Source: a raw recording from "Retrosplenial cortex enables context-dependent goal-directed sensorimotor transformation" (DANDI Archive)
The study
Thirsty head-fixed mice learn to lick for water within 1 s of a 3 ms whisker deflection, but only in one of two background noises, alternating every 20 trials; licking after a 10 ms tone is always rewarded. It asks how context changes the flow of cortical activity from sensation to movement.

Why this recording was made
One of many imaging sessions with calcium indicators or calcium-insensitive controls; this clip was not chosen for its content. Awake female, left dorsal cortex through cleared skull; GCaMP6f in layer 2/3 excitatory neurons (line inferred), brighter meaning more population calcium. One dF/F panel: each pixel's 25th percentile subtracted, -2.3% black to +3.5% white. Anterior right, lateral up, midline along bottom. Clip 0-29.85 s, 200 frames, each averaging 15 raw frames (0.15 s). Pink noise (whisker not rewarded): whisker 2.9 s, first lick ~3.4 s, no water; tone 14.3 s, no lick response; whisker 24.8 s, first lick ~25.4 s, no water. Approximate atlas positions (x from left, y from top, %): whisker S1 (36,42), whisker S2 (34,26), auditory (26,18), tongue/jaw M1 (74,52), whisker M1/M2 (70,81), retrosplenial (43,90). Limits: no single cells, no haemodynamic, motion or bleaching correction; other movements unlisted; top right corner outside brain.

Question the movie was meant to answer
Does brightness change around the whisker, tone and lick times, and if so where and when?

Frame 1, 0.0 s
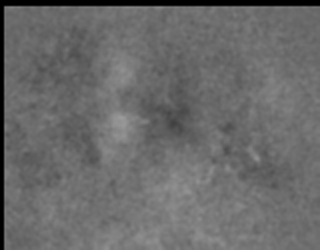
Layer 2/3 excitatory neurons across the left dorsal cortex of a thirsty, awake mouse are close to their low-activity baseline, about 3 s before the first whisker deflection. GCaMP6f brightens when these cells spike and calcium enters. Each pixel pools many cell bodies and their neuropil, so the signal reports populations. From other work, a whisker deflection reaches whisker S1 and S2 through brainstem and thalamus within tens of milliseconds, then spreads to whisker motor cortex. If the mouse licks, tongue/jaw motor cortex and much of the dorsal cortex become active. A tone enters through auditory cortex.

Here pink noise signals that whisker licks earn nothing, yet the mouse will lick after both deflections and ignore the rewarded tone, so the clip tests whether cortical activity follows the stimulus, the movement or both.

At present most areas sit near their 25th-percentile level. Two faint elevations lie close to whisker S1 and S2, probably spontaneous activity or small whisker movements, while the cortex just anterior to whisker S1 and a patch around auditory cortex are slightly lower. Fine streaks toward frontal cortex follow vessel-like lines, so brain motion or blood volume could contribute to these weak differences.

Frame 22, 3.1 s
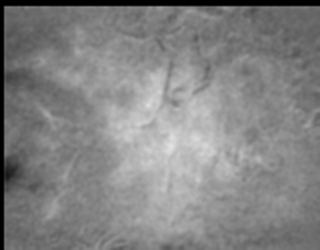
Excitatory neurons respond in two steps after the deflection, first locally and then across much of the dorsal cortex. In the frame that spans the deflection (2.85-3.0 s), a compact focus just anterior to the atlas point for whisker S1 rises from about 0.6% to 1.6%, and it strengthens and widens toward S1 at 3.0 s. Its timing fits a touch response in the anterior whisker or snout field, but a weak patch was already there, so an early whisker or face movement is also possible.

By 3.1 s, 0.3 s before the first detected lick, the rise is broad. It takes in whisker S1 but is strongest anterior and medial to it, probably in limb and trunk cortex; tongue/jaw M1 is only modestly raised. In other work a C2 deflection first activates two focal spots, whisker S1 and S2 (PMC8285666), so this breadth suggests that lick preparation or a body movement has joined. Part of it need not be calcium: sensorimotor cortex of a calcium-insensitive mouse in this study brightens by about 1% just as fast after a deflection, before its lick.

The cortex was not quiet beforehand. Spontaneous activity spread over posterior and medial sensorimotor cortex near 1.0 s and faded by 1.5 s, and a patch near auditory cortex brightened from about 1.7 s without a tone.

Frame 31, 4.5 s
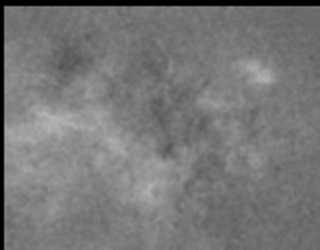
Excitatory neurons in sensorimotor cortex anterior and medial to whisker S1 fire a strong burst around the first lick, then quieten within about a second. Their GCaMP6f signal exceeds the display range from 3.3 to 3.9 s, so its true peak is hidden. Position suggests limb and trunk areas, so a body movement accompanying the lick is a likely driver. Tongue/jaw S1 rises to about 2.4%, but neither whisker S1 nor tongue/jaw M1 forms a comparable focus, which argues against a purely sensory response or isolated tongue command.

The area past the display ceiling shrinks by 3.6 s, but at 3.9 s activity extends posteriorly, and by 4.2 s two weaker patches flank a vessel. This changing shape suggests continuing activity, perhaps from ongoing movement, rather than calcium decay alone. By 4.5 s the focus has gone, leaving a weak posterior-medial band and a small lateral frontal patch that has persisted since about 4.1 s. Dark vessel lines begin to show over the old focus, probably as blood absorption grows. The two posterior flashes at 3.3-3.6 s follow vessels and are not neural: surface veins brighten in the same way in the calcium-insensitive mouse when it moves, and in other work midline and meningeal veins lose haemoglobin early in locomotion (PMC11931294). Brain displacement may add to them.

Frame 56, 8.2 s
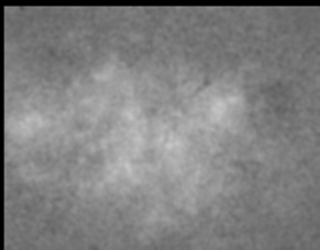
Arteries over the sensorimotor cortex probably dilate after the lick-related burst, and neurons then keep switching between regional patterns although no deflection or tone occurs. Branching dark lines and the tissue around them deepen from 4.65 s and reach about 1.2% below baseline in limb cortex near 5.0 s, roughly a second after the burst ended. The calcium-insensitive mouse darkens in similar branches after movement, so blood absorption is the likely main cause. Most of it lifts by 5.25 s, faster than in that mouse, so renewed firing probably contributes.

At 5.1-5.3 s activity concentrates posterior to whisker S1, probably in visual or parietal association cortex, and in lateral frontal cortex. By 5.7 s the posterior focus has gone and auditory cortex has risen. It peaks past the display ceiling at 6.0-6.2 s and is nearly gone by 7.0 s. Pink noise is steady, so spontaneous firing or a self-made sound could explain this repeat of the earlier auditory patch. Posterior and medial cortex falls below baseline as auditory cortex rises, then posterior cortex rebounds by 6.6 s, so spiking probably dropped and resumed.

At 6.8-7.7 s the strongest site lies between tongue/jaw S1 and M1, with a weaker rise anterior to whisker S1. This would fit mouth or forelimb movement. By 8.2 s activity is diffuse, reaching medial to whisker S1.

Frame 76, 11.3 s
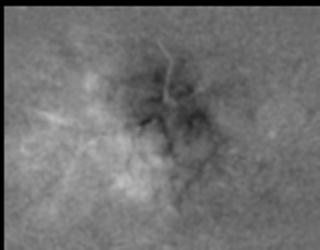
Excitatory neurons build a sensorimotor burst in two waves without a deflection or tone, so this pattern needs no task stimulus. At 8.4 s three foci appear together, medial to whisker S1, near whisker S2 and in posterior cortex, and they soften into diffuse posterior activity by 8.7 s. At 9.0 s auditory cortex and the cortex anterior to whisker S1 are active; both weaken by 9.3 s. At 9.8 s a compact focus lies at the anterior-medial edge of whisker S1, with weaker activity near S2. This resembles a whisker response, so whisking or self-touch is a plausible cause.

The focus grows into a broad first wave that passes the display ceiling at 9.9-10.1 s, probably in limb and trunk cortex, while displaced vessel edges show that the body moved. The posterior veins brighten again. A second wave at 10.5-10.9 s starts in tongue/jaw S1 and then concentrates medial to whisker S1, probably in trunk or hindlimb cortex.

From 11.1 s the cortex anterior to whisker S1 darkens, and by 11.3 s central sensorimotor cortex is at or below baseline while posterior-medial activity persists. The darkening follows branching vessels and starts about 1 s after the first wave peaked, so increased blood absorption probably outweighs the fading calcium signal; reduced firing may add to it.

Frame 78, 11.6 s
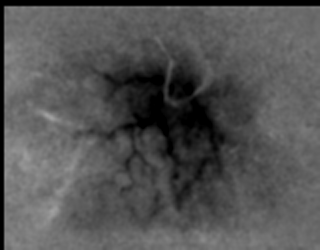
Blood vessels supplying the recently active sensorimotor cortex are probably dilating, and their extra haemoglobin now hides much of the neurons' calcium signal. In about 0.3 s the darkening around the anterior and medial edge of whisker S1 deepens past the display floor (-2.3%), so its true depth is unknown. It runs along branches that thicken and extend posteriorly and medially, as expected when active tissue signals its arterioles to relax and dilation spreads along surface arteries. In other work limb-cortex arterioles begin to dilate about 0.6 s after locomotion starts (PMC7556878), so the first wave at 10.1 s, rather than the 10.8 s one, is the likelier trigger. Branches of the same kind darken sensorimotor cortex by at least 1.6% after movement in the calcium-insensitive mouse, which supports blood as the main source. A hooked vessel and two posterior ones stay brighter than their surroundings; they may be veins, which dilate little this early.

Posterior-medial activity also ends: two small patches outlast the rest at 11.4 s, then fade by 11.6 s. Their neurons have probably quietened, though spreading absorption could account for part of the loss. Low brightness here therefore cannot be read as silent cortex.

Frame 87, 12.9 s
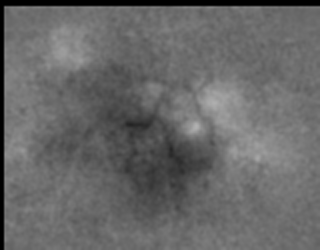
Excitatory neurons in the darkened sensorimotor cortex probably resume firing before the blood signal has cleared. The darkening stays at its greatest extent from about 11.7 to 12.2 s, past the display floor, then mostly lifts by 12.6 s. Tissue between the vessels recovers sharply from 12.3 to 12.4 s, while the branching vessels stay dark. In the calcium-insensitive mouse the order is reversed: the branches fade first and a diffuse darkening goes last, at a somewhat slower pace. Clearing blood alone therefore fits poorly, and renewed firing is a plausible addition, although one control animal cannot settle the share.

Auditory cortex becomes active from 12.2-12.3 s, about 2 s before the tone, and remains raised at 12.9 s. Its repeated tone-free activation means a later rise there need not be evoked by the tone.

Between 12.6 and 12.9 s, neurons anterior-medial to whisker S1 form a compact focus, joined by a broader patch between tongue/jaw S1 and M1 that extends toward frontal cortex. With no deflection or tone, forelimb or mouth movement is plausible. Cortex medial to whisker S1 stays dim, perhaps from residual blood absorption.

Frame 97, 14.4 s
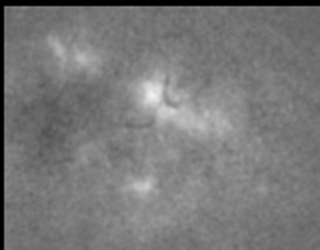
Excitatory neurons in sensorimotor cortex fire together within about 0.1 s of the tone, although no lick will follow. The strongest focus, just anterior to whisker S1, was absent at 14.1 s. A band now runs from it toward tongue/jaw M1, and a separate focus lies well medial to whisker S1. Small face or limb movements triggered by the sound are plausible, since tones move the whiskers and face of mice in other work, but similar bursts arose earlier without a stimulus, so coincidence remains possible.

Auditory cortex was active before the tone: it peaked near 13.3 s, faded by 13.7–14.0 s, then rose again as two small foci by 14.1 s. They are little changed at 14.4 s, so this frame shows no clear added response; two auditory fields are one possible explanation.

The sensorimotor darkening largely cleared by 14.1 s, consistent with blood volume returning toward baseline. Posterior cortex, weakly active until 13.7 s, has quietened.

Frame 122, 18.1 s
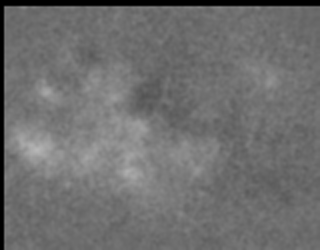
Excitatory neurons around tongue/jaw cortex become strongly active although the mouse did not lick in response to the tone, so activity here cannot be taken as a sign of that lick. The auditory foci edge up to about 1.6-1.8% at 14.6 s and fade by 15.2 s, no more than auditory cortex reached before the tone. By 15.0 s the focus anterior to whisker S1 has given way to patches posterior-medial to tongue/jaw M1 and in anterolateral motor cortex. At 15.6 s a broad burst fills the cortex between tongue/jaw S1 and M1 and reaches frontal cortex. It is still strong at 16.2 s, about 1.9 s after the tone, which suggests sustained firing, perhaps with unlisted mouth or forelimb movement, rather than a direct sensory response.

From 16.5 s the sites alternate. Neurons just anterior to whisker S1 flare at 16.5 s and again, more strongly, at 17.1-17.3 s (about 2.6%), while probable visual or parietal cortex stays active and the tongue/jaw and frontal sites fade and return from frame to frame. No deflection occurs, so whisking, touch by the mouse itself or spontaneous firing could drive the whisker-edge site. By 17.6 s a band runs from posterior cortex to trunk and hindlimb areas and frontal cortex is darker. Frontal and tongue/jaw sites return briefly at 17.9-18.0 s, which points to fluctuating firing rather than lasting blood absorption. By 18.1 s the band is fading and breaking into patches.

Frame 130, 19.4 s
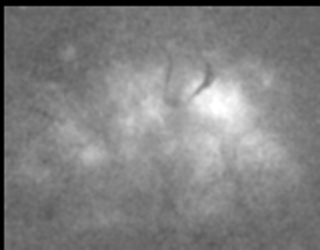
Excitatory neurons between tongue/jaw S1 and M1 build the strongest burst since the tone, although no deflection, tone or listed lick accompanies it. Activity shifts forward from the fading posterior band: by 18.6 s three sites are active, this one plus smaller foci posterior-medial to tongue/jaw M1 and in anterolateral motor cortex. The main site reaches the display ceiling at 19.05 s, dips slightly and reaches it again by 19.4 s, while the other two peak near 19.05 s and then soften. Together they resemble the burst at 15.6-16.4 s, so a recurring mouth or forelimb movement is a plausible cause, with sustained firing and calcium build-up over about 0.6 s.

Neurons just anterior to whisker S1 join later. Their cortex is still dim at 18.8 s, then rises through 19.4 s, perhaps as the movement involves more of the body or returns touch signals. A focus posterior-medial to whisker S1 peaks near 18.9 s and weakens. The vessel beside the main burst stays dark, probably because its blood blocks fluorescence, with any dilation adding to this.

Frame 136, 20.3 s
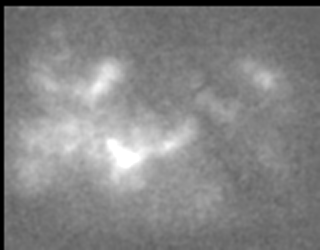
Excitatory neurons end the burst near tongue/jaw M1 and within about 0.15 s switch to a different, widely distributed pattern, again without a stimulus or listed lick. The burst peaks near 19.5 s and the site just anterior to whisker S1 at 19.5–19.6 s. Both then fade, leaving weak, diffuse activity by 20.0 s.

At 20.1 s, three distant sites brighten together: the cortex around whisker S2, a larger focus medial to whisker S1, probably trunk cortex, and lateral frontal cortex. No travelling front links them at this sampling, so shared thalamic input or fast long-range cortical connections are likely. Whisker S1 forms no comparable focus, making a simple whisker touch an unlikely cause. A postural movement or a spontaneous network event remains possible.

By 20.3 s, the medial focus extends forward as an arc toward probable limb cortex, and posterior, probably visual, cortex strengthens. The frontal site is already softening. The vessel beside the old burst loses contrast as that burst disappears, so its darkness mainly reflected the brighter tissue around it.

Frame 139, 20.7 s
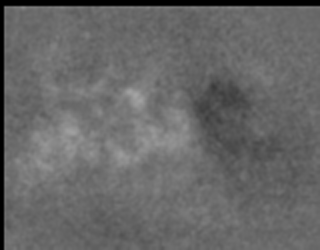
Excitatory neurons end the widespread event together. The sites near whisker S2, medial to whisker S1 and in lateral frontal cortex all dim by 20.4 s and are weak or gone by 20.7 s. A loss over about 0.4 s is what GCaMP6f decay would give if firing nearly stopped, so the event was probably one brief shared volley. Posterior, probably visual, cortex and the limb cortex anterior-medial to whisker S1 fade more slowly, suggesting some continued firing.

Meanwhile, cortex posterior-lateral to tongue/jaw M1 falls below baseline. The darkening begins near 20.4 s, about 0.9 s after the burst there peaked, and deepens through 20.7 s, extending over tongue/jaw M1. The site and delay match the earlier blood-volume response, but this patch is diffuse rather than branching, so small-vessel dilation and reduced firing may both contribute. If blood dominates, the medial site should darken around 21.3 s.

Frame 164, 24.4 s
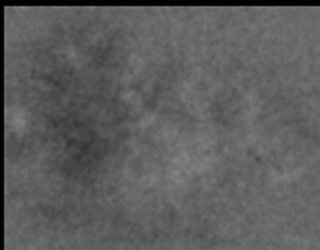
Excitatory neurons keep activating in patches between two rounds of darkening that may combine blood absorption with reduced firing. The cortex near tongue/jaw S1 is darkest at 21.0 s, about 1.3% below baseline and 1.5 s after its burst, and clears by 21.8 s. The medial and S2 sites active at 20.1 s dip by no more than 0.2% near 21.3 s, despite their stronger burst, so the blood-volume prediction largely fails there. Neurons at the anterior edge of whisker S1 instead form a compact focus at 21.3 s, which weakens by 21.9 s as auditory cortex brightens without a tone, peaking near 22.2 s.

At 22.4-22.5 s limb, posterior and tongue/jaw cortex are slightly raised. From 23.3 s the tongue/jaw and posterior cortex dim while the auditory focus persists; by 23.9 s the posterior darkening is deepest and also covers auditory cortex. No strong local burst preceded either patch, so a network quieting is as plausible as dilation. At 24.0-24.2 s neurons near tongue/jaw S1 and at the anterior edge of whisker S1 fire a brief burst, which fades by 24.4 s.

The posterior darkening is lifting at 24.4 s but still reaches the posterior edge of whisker S1. The deflection, about 0.4 s away, will therefore meet an uneven baseline, and recovery alone could brighten posterior cortex.

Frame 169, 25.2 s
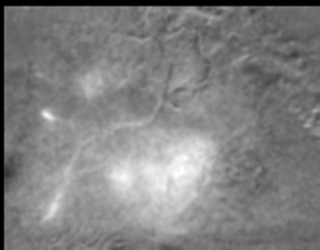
Excitatory neurons at whisker S1 and S2 probably give a weak sensory response first, and a much larger medial burst follows before the first lick. At 24.9 s, about 0.1 s after the deflection, faint compact patches appear at whisker S1 and near S2. They rise by only about 0.5% from a recovering baseline, but both lie where touch responses are expected; a separate patch toward auditory cortex was present before the deflection.

The cortex between whisker S1 and tongue/jaw S1 meanwhile darkens. The dimming began by 24.6 s, before the deflection, but is deepest at 24.9 s and lifts by 25.2 s. In other work a deflection briefly suppresses tongue/jaw cortex in mice trained to delay licking (PMC8285666), so suppression could add to a decline already under way.

By 25.1 s activity spreads through cortex medial to S1, probably trunk, hindlimb and adjacent parietal areas. By 25.2 s a compact posterior focus and a larger anterior one are near the display ceiling, about 0.2 s before the lick. Tongue/jaw M1 and whisker M1/M2 form no comparable focus. As at 3.1 s, this favours body movement or arousal preceding the lick, and sharp vessel edges show that the brain shifted. About 1% of the rise could be non-calcium, judging from the calcium-insensitive mouse. The two bright posterior streaks follow vessels and are probably veins losing blood or shifting.

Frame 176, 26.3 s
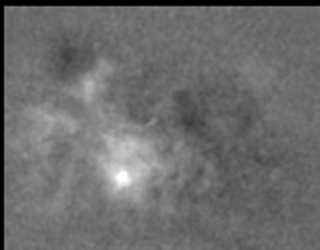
Excitatory neurons in cortex medial to whisker S1 fire in two waves around the unrewarded lick, the larger one after it. The pre-lick burst softens at 25.4-25.5 s while activity spreads to the whisker S1/S2 border, posterior cortex and, by 25.8 s, the area posterior-lateral to tongue/jaw M1. At 25.9 s the medial burst rises past the display ceiling. Vessel edges and the two posterior streaks have mostly faded by 25.8 s, so brain motion alone is unlikely to explain this burst. Continued licking, posture change or touch feedback is plausible; a response to the missing water cannot be excluded.

The burst collapses within 0.4 s, leaving one compact focus at 26.3 s, probably in trunk or parietal cortex, where firing may persist. Cortex anterior to whisker S1 darkens meanwhile, suggesting blood absorption plus reduced firing. A dark patch near auditory cortex, visible since about 25.4 s, starts too early for the lick's blood response. A similar dimming accompanied the first lick and the movement near 10.4 s. In other work auditory cortex is on average suppressed during locomotion (PMC10499203), so movement-related suppression is a plausible cause.

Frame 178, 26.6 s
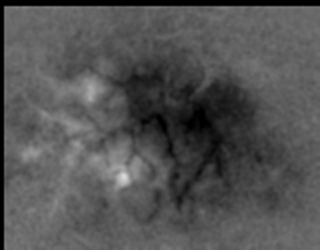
Surface arteries over sensorimotor cortex are probably dilating after the lick-related activity, and the added haemoglobin again absorbs fluorescence. Darkening spreads by 26.4 s from just anterior to whisker S1 toward tongue/jaw M1. By 26.6 s branching vessels stand out, some at the display floor. It develops quickly, about 0.7 s after the 25.9 s peak but about 1.4 s after the pre-lick wave at 25.2 s, so the earlier wave may have begun the dilation, as near 11 s. Tissue between the branches also darkens, so small-vessel filling and reduced firing may contribute.

The darkest cortex lies anterior to the strongest burst. Arteries may have dilated upstream, or lingering calcium may mask absorption medially, where dark vessels now cut the bright tissue into lobes.

Excitatory neurons at the compact medial focus dim progressively without moving, consistent with calcium decay or weakening firing. The patch near the S1/S2 border persists, and a small posterior, probably visual, patch appears by 26.6 s, so activity has not stopped everywhere. The earlier dark patch near auditory cortex is less distinct.

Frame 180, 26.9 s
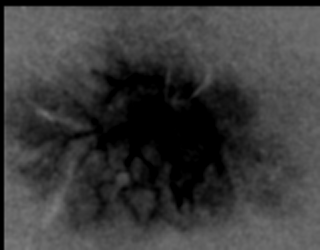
Arteries over sensorimotor cortex probably continue to dilate, about 1 s after the 25.9 s burst, so blood absorption now dominates the signal. Within 0.3 s the darkening deepens past the display floor and spreads from the cortex anterior to whisker S1 across most of S1, medially, and posteriorly along branches. Dark vessels join into loops around paler tissue. Mouse surface arteries are known to interconnect this way, and dilation can travel along their walls, which would explain spread beyond the burst site.

Excitatory neurons at the medial focus and S1/S2 border have probably largely stopped firing. The border patch is nearly gone by 26.7 s and the posterior patch by 26.9 s, while the medial focus remains only just above its surroundings. Its fading as nearby vessels darken fits the idea that calcium had masked absorption there, but their shares cannot be separated.

The two posterior streaks and the hooked vessel stay brighter than their surroundings, as at 11.6 s, which fits veins that fill little while the arteries dilate.

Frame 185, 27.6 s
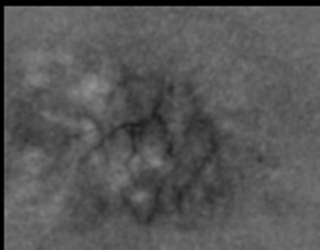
Excitatory neurons in and around the darkened sensorimotor cortex probably resume firing before the arteries have returned to baseline. The darkening is deepest at 27.0 s and mostly lifts by 27.6 s. Tissue between the vessels brightens first, especially from 27.3 to 27.4 s, while the branching arteries stay dark, though fainter. As at 12.4 s, this order is the reverse of that in the calcium-insensitive mouse, where branches fade before the diffuse darkening, so clearing blood alone fits poorly, and the patchiness also favours local firing.

The first local rise, just posterior to whisker S1, appears at 27.2 s while its surroundings are still dark; it lies beside a bright vein, so blood may shape it. By 27.4 s tissue medial to S1 follows, partly at the old trunk/parietal focus, and by 27.6 s the cortex between S1 and auditory cortex and scattered posterior-lateral sites join. With no listed stimulus or lick, this could be spontaneous activity or an unlisted movement.

A posterior, probably visual, patch darkens latest, staying at the display floor from 27.0 to 27.3 s. That is about 0.5 s after the small activation there, so a local blood response or dilation spreading along arteries is plausible.

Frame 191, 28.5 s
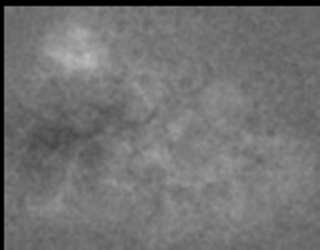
Surface arteries over sensorimotor cortex probably narrow back toward baseline, while excitatory neurons shift activity to auditory cortex without a tone. The vessel branches fade steadily from 27.6 to 28.2 s, clearing first near tongue/jaw M1 and last medial to whisker S1. Medial tissue then brightens abruptly by 28.4 s, so renewed weak firing probably adds to vessel recovery. The earlier foci there had faded by 27.9 s, so that first resumption of firing was brief.

The auditory focus starts small at 27.8 s, strengthens by 28.2 s and persists at 28.5 s, which suggests sustained firing. At 28.1 s a brief focus appears at the anterior edge of whisker S1, with a weaker rise lateral to tongue/jaw M1.

Posterior, probably visual and parietal, cortex is raised until 28.1 s, then dims sharply by 28.2 s and stays dark. As near 6 s and 23.3 s, posterior cortex drops while auditory cortex is active, suggesting a recurring network pattern. Reduced firing probably explains the fast onset, with delayed blood absorption deepening it.

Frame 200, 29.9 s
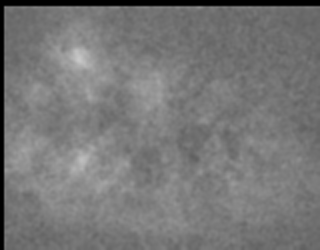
Excitatory neurons activate a series of sensorimotor sites without a listed stimulus or lick. At 28.8 s a focus appears posterior-lateral to whisker M1/M2, probably in limb cortex, and softens by 28.9 s. Activity then gathers between whisker S1 and tongue/jaw M1, peaking there at 29.4 s. By 29.7 s that site has quietened and the anterior edge of whisker S1 is active instead, fading by 29.9 s. A limb or face movement followed by touch or whisking is plausible, but a spontaneous sequence would look similar.

The auditory focus weakens by 29.1 s, then returns as compact foci at 29.4 and 29.9 s. Posterior cortex recovers between 29.1 and 29.4 s, and its visual or parietal foci now coexist with auditory activity, so the opposition I suggested is not consistent.

Slight darkening near the 29.4 s site may begin a blood response. The clip ends with activity still shifting, so much of it is not tied to the listed task events.

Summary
Layer 2/3 excitatory neurons raise GCaMP6f fluorescence when they spike, so each pixel reports population activity, mixed here with absorption by blood. Activity shifted between areas throughout the clip. At the first deflection (2.9 s), a compact focus rose at the anterior edge of whisker S1, and a broad sensorimotor rise followed at 3.1 s, before the lick, staying past the display ceiling from 3.3 to 3.9 s. Around the unlicked tone (14.3 s), sensorimotor foci appeared by 14.4 s, and cortex between tongue/jaw S1 and M1 burst at 15.6-16.4 s. After the second deflection (24.8 s), faint S1 and S2 patches at 24.9 s were followed by a larger burst medial to S1 at 25.1-25.2 s, before the lick, and a stronger one at 25.9 s.

Comparable bursts arose without listed events at 10.1-10.9, 19.1-19.5 and 20.1 s, perhaps from unlisted movements or spontaneous network activity. Arteries probably dilated after some bursts, darkening cortex along branches at 4.7-5.0, 11.3-12.2 and 26.4-27.3 s. In the last two, tissue between the branches brightened first, probably as firing resumed.

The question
Partly. Brightness changes around all three stimuli and both licks. After each deflection the main rise is anterior and/or medial to whisker S1 and starts before the lick (3.1-3.3 s; 25.1-25.2 s); the second lick is followed by a larger peak (25.9 s). Local whisker responses are suggested twice but differ: a focus anterior to the S1 atlas point at 2.9-3.0 s, and weak S1 and S2 patches at 24.9 s. The first site also lit up at the tone and at 17.3 and 19.6 s without a deflection, so it is not specific to touch. Tongue/jaw M1 forms no comparable focus at lick onset. Near the tone, sensorimotor cortex brightens (14.4 s), but auditory cortex was already active and shows no clear addition. A calcium-insensitive mouse in this study brightens by about 1% over sensorimotor cortex just after a deflection, so part of each broad rise may be blood or movement. Because similar bursts occur without events, two whisker trials and one tone cannot separate sensation, movement and coincidence. Both whisker trials share one context, so context effects are untested.

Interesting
1. Branching darkening followed three movement-like bursts (3.3-3.9, 10.1-10.9 and 25.2-25.9 s), beginning about 1 s after the first strong activity and spreading beyond the active site. After the 19.5 s burst it was diffuse, and after the strong 20.1 s event almost absent. Neurovascular coupling may differ between bursts or regions, or body movement itself may drive the branching form. The calcium-insensitive mouse shows similar branches, so I am confident blood contributes, but not of its share. Interleaved isosbestic excitation or green reflectance in the same mouse could test this.

2. Auditory cortex brightened repeatedly without a tone (near 1.7-2.7, 6.1, 9.0, 13.3, 22.2 and 28.5 s) and tended to dim during the movement-like bursts. The recurrence is clear; the cause is not. Self-made sounds, arousal or spontaneous firing could explain the rises, and movement-related suppression the dips. Microphone, face video and pupil recordings, with and without noise, could distinguish them.

3. Cortex near S2, medial to S1 and in lateral frontal cortex brightened within one 0.15 s frame at 20.1 s, and the first two of these sites were active together at 8.4 s. This may be a recurring network linked by cortical connections or shared thalamic input. Confidence is low to moderate. Lag analysis of raw frames across sessions, then silencing one site, could test it.

